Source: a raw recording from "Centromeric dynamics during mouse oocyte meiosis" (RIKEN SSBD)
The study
A collection of confocal time-lapses of mouse oocytes on SUMO, PIAS ligases, Sgo2 and PP2A at centromeres, and on centromeric cohesion. This is one recording of many and was not chosen for what it shows.

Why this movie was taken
It belongs to a set in which a dominant-negative PIAS is tethered to kinetochores by fusion to CENP-C, through a Rec8 fragment that is, by its name, cleavable (Rec8f, here) or non-cleavable (Rec8f(nc), other movies). Left panel: green is mNeonGreen on the fusion, magenta is H2B-mCherry (chromosomes); maximum projection of 10 planes 2.6 µm apart, so depth is lost. Right panel: transmitted light, middle plane only. Field 30 µm, 0.119 µm per pixel. 147 frames about 6.02 min apart, 0 to 879 min; time zero is the first frame and its meiotic stage is not recorded. One frame is missing and black. Whole-field jumps are probably the microscope re-centring. Images are smoothed, gamma 0.8, with fixed contrast per channel, so weak green may be mostly background; bleaching is uncorrected.

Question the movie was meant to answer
How do the chromosomes and the tethered fusion behave over time in an oocyte expressing the cleavable version?

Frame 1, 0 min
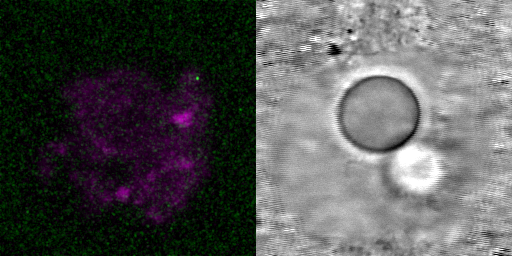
The system is a mouse oocyte, a cell that waits in prophase I with its homologous chromosomes already joined as bivalents. When it resumes meiosis, the nuclear envelope breaks down, a spindle captures the kinetochores, and at anaphase I separase cleaves the cohesin subunit Rec8 along chromosome arms. Sgo2 and PP2A protect centromeric Rec8, so sister chromatids stay paired until meiosis II. Here CENP-C carries a dominant-negative PIAS SUMO ligase to kinetochores through a Rec8 fragment. The construct's name, mNeonGreen-PIAS(dn)-Rec8f-CENP-C, puts the tag on the PIAS side of the linker, so if separase cuts that linker, tag and inhibitor should leave kinetochores together at anaphase I, limiting the block mainly to meiosis I.

The oocyte is now in prophase arrest, with an intact germinal vesicle. Smooth nucleoplasm about 23-25 µm across excludes the granular cytoplasm and holds a dense, round nucleolus about 9 µm wide; the bright body beside it is probably a second, out-of-focus nucleolus. H2B-mCherry shows decondensed chromatin spread through the nucleus, with a few brighter clumps that are probably clustered pericentromeric heterochromatin, and no individual bivalents. The fusion shows no convincing kinetochore pattern: one tiny spot stands out of the noise, so the protein is probably still scarce, perhaps because its mRNA was recently injected.

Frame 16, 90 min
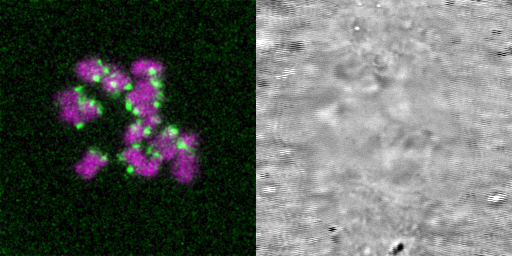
The oocyte has resumed meiosis: between 36 and 42 min the germinal vesicle broke down, as its envelope and both nucleoli vanished within one frame and granular cytoplasm began to mix in. Rising Cdk1 activity probably drove this and the condensation of the diffuse H2B chromatin into separate compact masses, most likely bivalents, some touching. They remain unaligned in a loose group that shortens after about 72 min, so a bipolar spindle is probably still forming.

The fusion became faintly visible on chromosomes by 48 min and bright by 60 min, at first in clumps, then by 90 min in discrete foci along chromosome edges, as expected for kinetochores separating from clustered centromeres. A weaker haze of fusion also coats the arms. Such fast loading just after breakdown suggests that cytoplasmic fusion gained access to centromeres, or that M-phase kinases promoted CENP-C binding. Ongoing translation could contribute, but scarcity alone, as I first proposed, now seems less likely. The linker is evidently still holding the tag, as expected before separase activation.

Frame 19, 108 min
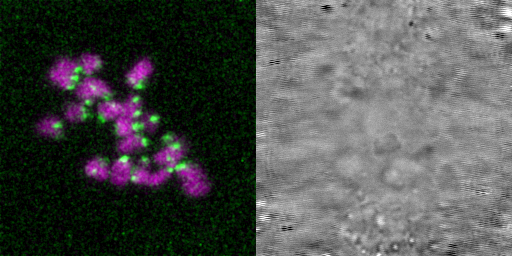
The oocyte is in early prometaphase I, about an hour after envelope breakdown, and its chromosomes are being spread and individualised rather than aligned. The H2B masses now form a looser, branching array, lengthened from roughly 19 to 24 µm. Some clumps have opened into separate bodies, leaving at least a dozen visible, though fewer than the mouse's 20 bivalents because neighbours still touch or overlap in projection.

Many outer chromosomes turn their fusion foci toward the middle of the group and their arms outward. In other mouse oocytes, microtubules growing from a central mass push arms outward while kinetochores stay nearer the microtubules, so an early spindle is probably doing this here, although no microtubules are labelled. Few bivalents clearly show kinetochores stretched to opposite ends, so stable biorientation is unlikely yet.

The foci stay bright and no homologues have visibly segregated, consistent with an uncut linker. The shrinkage I noted at 90 min has reversed.

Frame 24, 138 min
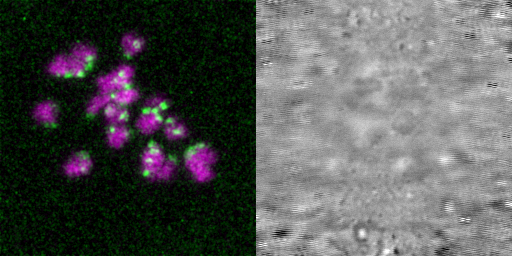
The oocyte remains in prometaphase I, about an hour and a half after envelope breakdown, and its bivalents are still being moved individually rather than gathered onto a plate. The scattered group stays about 24 µm long and broadens from about 15 to 18 µm, while its internal arrangement changes: by 120-126 min roughly 17 bodies can be told apart, then several regroup into clumps, so this is active reshuffling. One bivalent beside the upper clump appears to travel about 5 µm outward, while a neighbour joins the central group.

Many bivalents now show two fusion foci, as expected if each homologue's paired sister kinetochores form one spot. The foci often lie on the same side, and outer bivalents still turn them inward, suggesting lateral or immature microtubule attachments. At 132 min one central bivalent has foci at opposite ends, but it does not keep that clear arrangement, so any biorientation there is probably unstable.

The fusion remains bright at kinetochores, giving no sign of linker cleavage.

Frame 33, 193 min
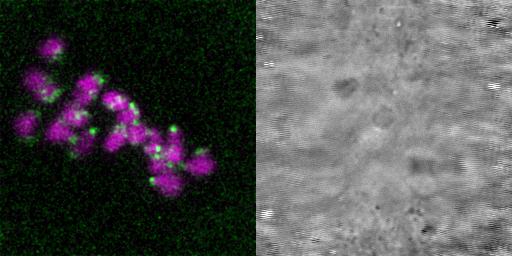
The oocyte is now about two and a half hours past envelope breakdown and has begun to gather its bivalents, though it remains in prometaphase I. The scattered group keeps a length of about 24-25 µm but narrows from about 18-19 to 12 µm, becoming an uneven band that is tightest at one end. Spreading still dominates until about 157 min; most gathering comes from 169 min on, when an outlying bivalent probably moves 3-4 µm inward within one frame and then joins the band.

In other mouse oocytes, bivalents gather along the surface of a still-rounded spindle into a belt around its future equator, and spindle elongation and plate formation follow (PMC12457643). This band is probably an early belt seen partly edge-on, which would place the spindle axis roughly across it, but projection could exaggerate the shape.

By 193 min a few fusion foci project beyond their chromatin, suggesting pulled kinetochores. Most bivalents still lack clear opposite-ended pairs, so stable biorientation remains unproven. Since 90 min the typical focus has dimmed by about a third, and the fusion haze on the arms by more, while H2B holds steady. Bleaching or turnover could explain this slow fade; without homologue separation, it is not evidence of linker cleavage.

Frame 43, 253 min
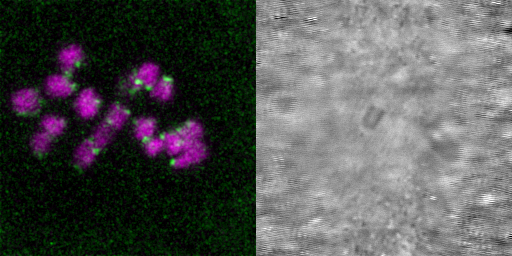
The oocyte is still in prometaphase I, about three and a half hours after envelope breakdown, and the gathering I described has not held. By 211 min the band has loosened into some 18 separate bodies, probably most of the 20 bivalents. By 223-241 min they border an irregular chromosome-free gap, and the group ends about 24 by 14 µm, so my edge-on belt at 193 min now looks doubtful. The array could instead be a loose belt turning toward us, or bivalents spread over an unstable spindle.

Many bivalents keep both fusion foci on one side, several facing the gap, which suggests that lateral or same-pole attachments still outnumber biorientation, although at 217 min at least one slim bivalent briefly carries foci at both ends. Between 241 and 253 min some bivalents regroup quickly: a row about 8-9 µm long appears mid-group, probably neighbours lined up rather than one stretched bivalent. Unaligned bivalents at this time are no sign of a delay, since mouse oocytes usually reach metaphase I about six hours after breakdown (PMC12436617).

Kinetochores retain the fusion, though typical foci are only about half as bright as at 90 min. No homologues visibly segregate, so the linker shows no sign of cleavage.

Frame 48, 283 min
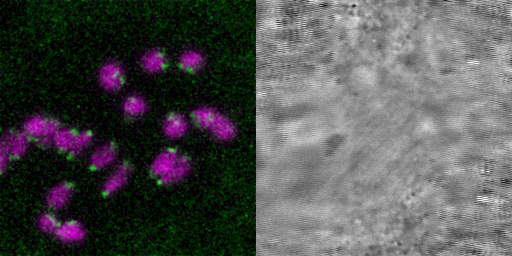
Some bivalents now appear to be pulled from both ends, although the oocyte as a whole is still in prometaphase I, about four hours after envelope breakdown. From 271 min one bivalent, and by 277 min a neighbour too, is drawn out to about 4-5 µm with fusion foci at opposite tips. The two lie roughly parallel and hold this arrangement to 283 min. This is the best evidence so far for biorientation, and their shared direction suggests a spindle axis. Faint streaks running the same way through the clear central cytoplasm in transmitted light may be spindle fibres.

Alignment is not improving, however. The group spreads from about 23 by 15 µm to at least 28 by 23 µm, partly leaving the field, perhaps because the spindle is growing while many attachments remain immature. Several outer bivalents still keep both foci on one side. The 9 µm row broke into separate bodies by 265 min, supporting neighbours rather than one stretched bivalent. Kinetochores retain the fusion, so nothing indicates linker cleavage.

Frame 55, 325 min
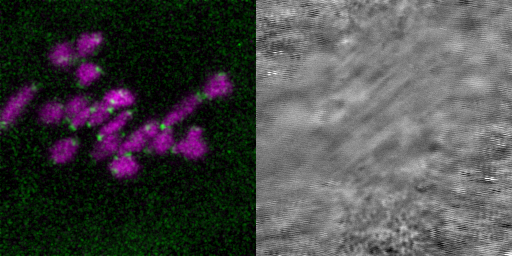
The oocyte is now converting more bivalents to biorientation, about four and three-quarter hours after envelope breakdown, but has not reached metaphase I. The two stretched bivalents of 283 min have become roughly four or five by 301 min, with fusion foci near opposite tips. Most lie parallel, and one reaches about 5-6 µm by 319-325 min. Arm cohesion and chiasmata probably resist this pull, holding homologues together.

Transmitted-light streaks become clearer along the same direction, strengthening the case that they are spindle fibres and mark the spindle axis. The spreading has also reversed: the group's shorter dimension falls from about 23 to 17 µm, and fastest gathering comes after 319 min, when outliers on both sides appear to move inward. The central bivalents crowd into a loose band roughly across that axis, perhaps an early plate.

Several bivalents still carry their foci on one side, and a few lie outside the band, so attachment correction is probably continuing. The fusion persists at stretched kinetochores and no homologues separate, indicating that tension alone does not release the tag.

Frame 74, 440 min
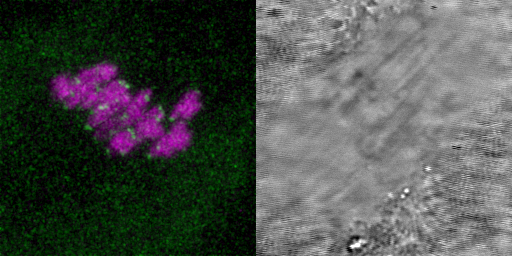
The oocyte has gathered its bivalents into a metaphase I-like plate, about six and a half hours after envelope breakdown. The chromosome group contracts from about 27 by 17 µm to a slanted band about 18 µm long and 7 µm thick, lying across the streaks that probably mark spindle fibres. This supports the tentative early plate at 325 min.

Inward movement is fastest before 343 min. By 361-385 min many bivalents lie parallel to the streaks, several with fusion foci near their tips, as expected when homologous kinetochores attach to opposite poles. The band then loosens and splits unevenly; one bivalent remains outside at 385-403 min, moves closer by 421 min and probably joins the plate by 440 min. Attachment correction was therefore probably still continuing.

The plate is imperfect: one bivalent sits off its flank, and some foci lie within the band, though projection may place them there. Foci look somewhat fainter, which bleaching or depth could explain; homologues remain together, giving no sign of anaphase or linker cleavage.

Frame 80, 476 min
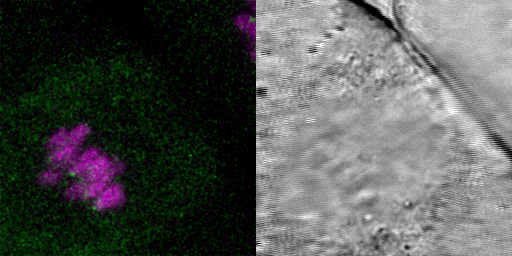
The oocyte has entered anaphase I, about seven hours after envelope breakdown, close to the eight hours usual for mouse oocytes (PMC12436617). Through 464 min, homologues stay joined across the plate, and at 446-452 min several bivalents lie parallel with fusion foci near opposite tips. By 470 min two chromosome sets are about 20 µm apart along the presumed spindle axis, with no visible bridge or laggard. Separase has therefore probably cut arm Rec8, and spindle elongation probably adds to the separation.

The fusion changes in the same six-minute step: kinetochore foci clear at 464 min fall to the level of cytoplasmic noise at 470 min, while H2B dims by less than a fifth. Because the tag sits on the PIAS side of the linker, this is what cutting would look like. At 476 min H2B has recovered in the remaining set and some faint foci have reappeared, weaker than before anaphase. Depth therefore probably exaggerates the loss at 470 min but does not explain all of it. In sister oocytes carrying the non-cleavable linker, foci dim at anaphase I but remain visible, which favours cleavage here, although weaker CENP-C binding could contribute. Returning foci could be uncut or newly loaded fusion.

At 476 min the outer set, mostly out of view, lies beyond the visible oocyte boundary, so it is probably entering a forming polar body.

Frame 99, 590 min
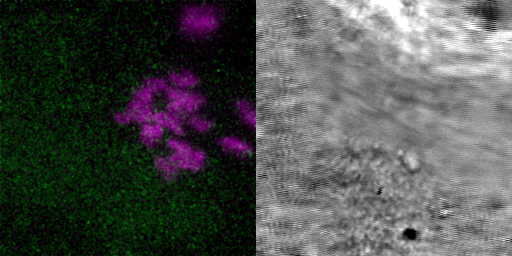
The oocyte has gone from the end of meiosis I into what is probably prometaphase II, with no sign of a nucleus forming in between, as is normal for oocytes (PMC12436617). By 494 min the retained set has packed into one mass about 9 µm wide, which stays compact through 530 min, as expected when Cdk1 activity falls only partly. The mass lengthens by 554 min, then opens abruptly: by 572 min separate chromosomes span about 20 µm, and at 590 min they remain unaligned, some near the field edge. Streaked clear cytoplasm beside them suggests a meiosis II spindle is forming. Each body is probably a sister pair, but overlap prevents counting, so premature sister separation cannot be excluded.

A compact H2B mass stays apart from the oocyte's set, supporting first polar body formation. The fusion partly returns on the packed chromatin: small clusters of foci are clearest at about 518-542 min, then fade as the chromosomes spread and are lost in noise by 566-572 min. Packing brings foci together and probably flatters them, but some fusion is evidently still bound, whether uncut, newly made and loaded while separase is inhibited again, or simply concentrated. So the loss at anaphase I was incomplete, and the fading on dispersal could reflect lower density as well as lost binding.

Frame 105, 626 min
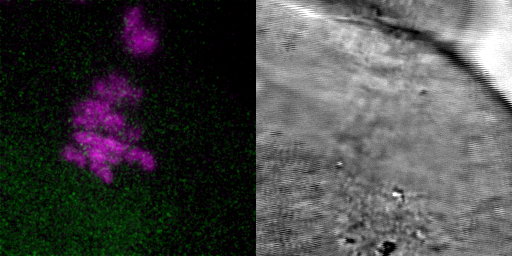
The oocyte is gathering its meiosis II chromosomes, apparently faster than it aligned the bivalents in meiosis I. The outliers at 590 min are drawn in by 596 min, and by 602 min most chromosomes form a band about 14 µm long and 9 µm wide, with one body left outside until about 608 min. After that, progress stalls: the band stays lumpy and roughly 10-11 µm wide at 626 min, so this looks like late prometaphase II rather than a settled metaphase plate.

Faint streaks, clearest up to 602 min, run roughly across the band and along the nearby oocyte surface. They suggest a spindle lying parallel to the cortex, as is usual in mouse meiosis II. Gathering to a band requires opposing pulls, which weakly favours sisters still being paired, but overlap hides individual pairs.

Kinetochores regain no convincing fusion foci, only noise-level specks. This fits a cut linker but says little alone, because foci on dispersed meiosis II chromosomes are also weak in sister oocytes carrying the non-cleavable linker. The compact outer H2B mass, probably polar-body chromatin, remains separate.

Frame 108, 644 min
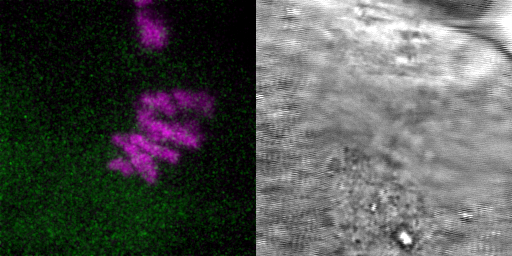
The oocyte is still in meiosis II without a stable metaphase plate, and its band of chromosomes is loosening. Gaps open by 638 min, and by 644 min several rod-like bodies lie roughly parallel to the faint spindle-like streaks, in a staggered group about 12 by 11 µm. In the last six-minute step the group moves about 4-5 µm along that direction, while the polar-body H2B mass and nearby cytoplasmic granules barely move. So the chromosomes, or spindle and chromosomes together, have really shifted; unbalanced pulling or a moving spindle could explain it.

The longest rod is about 7 µm, possibly a sister pair under tension or neighbours in line. No two clear sets appear, so this is not anaphase II. Loss of some sister pairing could cause such instability, but so could ordinary attachment correction.

Kinetochores still show no lasting fusion foci. The outer H2B mass now overlies a pale compartment with its own boundary, strengthening its identification as polar-body chromatin.

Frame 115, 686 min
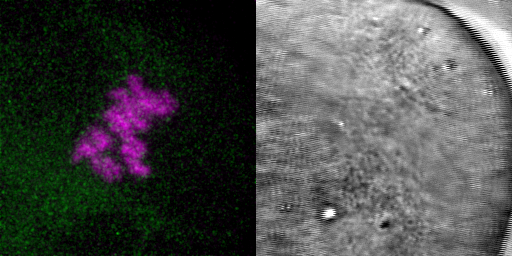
The oocyte is still in meiosis II about three and a half hours after anaphase I, gathering its chromosomes without keeping them in a plate. One body standing clear of the group at 650 min is rejoined by 662 min, and by 674 min the chromosomes form their most coherent band here, slanted and about 12 by 8 µm. That order fails within two frames: a notch appears at one end at 680 min, and by 686 min that end has opened into two limbs. The parallel rods of 644 min are no longer distinct. Repeated gathering and loosening suggests attachments are still being made and lost; some sisters may have separated early, but ordinary error correction remains possible. This is not anaphase II.

The polar-body H2B mass shifts sideways by about 10 µm relative to the oocyte's chromosomes and is leaving the field by 668-674 min, some 5-6 µm farther from them than at 644 min. Cytoplasmic granules drift the same way by about 6 µm, so the oocyte is probably rolling, perhaps with some spindle movement as well.

Kinetochores show no lasting fusion foci.

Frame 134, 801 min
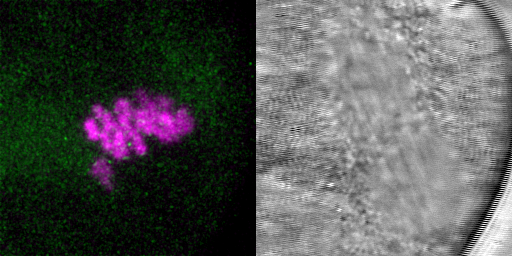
The oocyte now holds a clearer meiosis II spindle and keeps its chromosomes across the middle of it, but the plate still loses members about five and a half hours after anaphase I. The split end of 686 min is gathered back by 704 min. Gaps reopen at 722 min, with rods lying along the spindle axis, then close into a compact band by 747-765 min. Streaked clear cytoplasm, increasingly distinct from 747 min, extends on both sides of the band for some 25 µm, strengthening the case for a bipolar spindle parallel to the nearby cortex.

At 783 min one body lies outside the plate toward one pole; by 801 min a fainter one lies toward the other. Cohesion-poor single chromatids could behave this way, but so could incorrectly attached sister pairs; H2B cannot distinguish them. With most chromosomes central, this is not anaphase II.

A few fusion specks appear near chromatin at 801 min, but one also lies away from it, so kinetochore reloading is not established.

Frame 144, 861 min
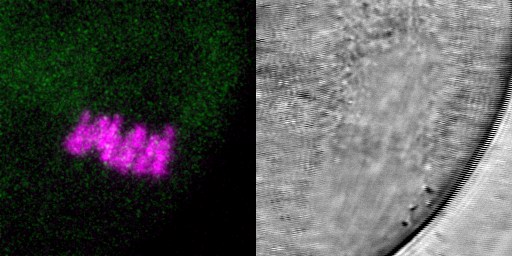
The oocyte has brought its chromosomes into the best-ordered meiosis II plate so far, about six and a half hours after anaphase I. The body lying toward one pole at 801 min travels a few micrometres back and joins the plate's end by 813 min, remaining a short projection at 819 min. No body then stands clear of the plate, although rods still project at 843-849 min. By 861 min roughly half a dozen parallel rods, probably overlapping chromosomes, form a band about 13 by 6 µm. Such order fits metaphase II with mostly paired, bi-oriented sisters and weakens the case for widespread cohesion loss; a few single chromatids remain possible.

The barrel-shaped spindle, about 25 µm long at 819-843 min, turns with its plate by roughly 25-30° and ends nearly parallel to the cortex. The oocyte edge shifts too, so whole-cell rolling may explain much of this.

The fusion specks of 801 min do not persist, so kinetochore reloading now looks unlikely. Sisters have not separated into two sets.

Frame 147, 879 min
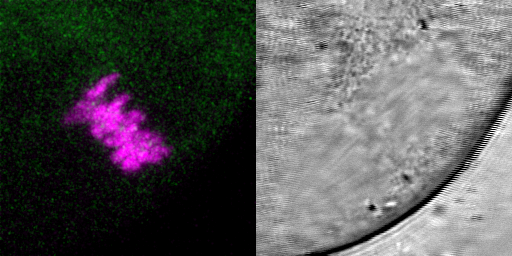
The oocyte holds its meiosis II spindle to the end of the recording, nearly seven hours after anaphase I, while one end of the plate again loosens. From 867 min a rod projects toward one pole there; by 873 min it and a neighbouring body reach about 8 µm along the spindle axis, and at 879 min the rod, about 5 µm long, remains displaced. This could be a stretched or separated sister pair, or two chromosomes in line. Most chromosomes stay central, so this is not anaphase II; in mammalian oocytes Emi2 holds metaphase II by inhibiting the APC/C until fertilisation (PMC4602232).

The plate and spindle streaks turn together by about 30°, ending almost parallel to the cortex. The oocyte edge changes direction less, so rolling probably contributes but the spindle may also pivot.

The fusion forms no lasting kinetochore foci; a speck away from chromatin at 873 min disappears. With the drop at anaphase I this fits linker cleavage, but the late absence is weak evidence: sister oocytes with the non-cleavable linker also carry only faint foci in meiosis II, so bleaching, dilution or altered CENP-C binding cannot be excluded.

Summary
A mouse oocyte must separate homologues in meiosis I while keeping sister chromatids paired for meiosis II. Separase cuts arm Rec8 first, while Sgo2-PP2A protects centromeric Rec8. This oocyte began in prophase arrest. Its germinal vesicle broke down at 36-42 min, its chromatin condensed into bivalents, and the CENP-C fusion became bright on them by 60 min. In prometaphase I, bivalents gathered by 193 min, scattered again, and from 271 min some were stretched with fusion foci at opposite tips. A metaphase I-like plate formed by about 361-385 min, loosened, and was re-established by 440 min. Homologues separated between 464 and 470 min, about seven hours after breakdown and close to the usual eight (PMC12436617), one set probably entering the polar body. The retained set stayed packed without visibly forming a nucleus, then dispersed by 572 min and gathered by 602 min. It repeatedly loosened and re-formed on a spindle beside the cortex, was best ordered at 861 min, and had not entered anaphase II by 879 min.

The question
The movie answers this partly. Chromosome behaviour is clear: bivalents align on a normal timetable, homologues separate by 470 min, and the retained chromosomes form an imperfect meiosis II plate. The fusion marks kinetochores from about 60-90 min through 464 min, including under tension (277-325 min), while slowly fading. At 470 min its foci fall to noise. They partly return on the packed chromatin (clearest at 518-542 min), and are lost again as chromosomes disperse by 572 min. By the construct's name the tag lies on the PIAS side of the linker, so the drop should report PIAS leaving. In three oocytes with the non-cleavable linker, foci dim at anaphase I but stay visible, which supports cleavage. The case is not complete: one other cleavable oocyte loses only part of its signal, and fusion returns on packed chromatin with either linker. Foci in meiosis II are weak with both linkers, so their late absence proves little. Effects on alignment or sister cohesion need uninjected controls.

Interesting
1. The fusion brightens on chromosomes between 48 and 60 min, just after nuclear breakdown, and does so in the other oocytes followed through breakdown, with either linker. Cytoplasmic protein may gain access to centromeres, or M-phase kinases may promote binding. The timing is clear, the cause uncertain. Delaying breakdown with milrinone would test whether loading follows breakdown or elapsed expression time.

2. Foci and arm haze fade from about 90 min although H2B does not, and the non-cleavable fusion fades too, so this is not cleavage. Meanwhile diffuse mNeonGreen-channel signal in the cytoplasm rises from about 270 min, is weaker around the spindle, and does not step up at anaphase I. The rise therefore does not need released tag; continuing synthesis, relocation or autofluorescence are likelier. Confidence is moderate for the trend and low for the cause. Uninjected oocytes and photobleaching with translation inhibited would help.

3. The meiosis II plate repeatedly loses order (644, 686, 801 and 879 min). Some sisters may have separated early, perhaps from meiosis I inhibition, but ordinary attachment correction or imaging stress could do this. Bodies outside the plate also appear in sister oocytes with either linker, so this does not single out lasting PIAS inhibition. The instability is clear, its cause unknown. Chromosome spreads with centromere staining, compared with controls, would distinguish single chromatids from pairs.

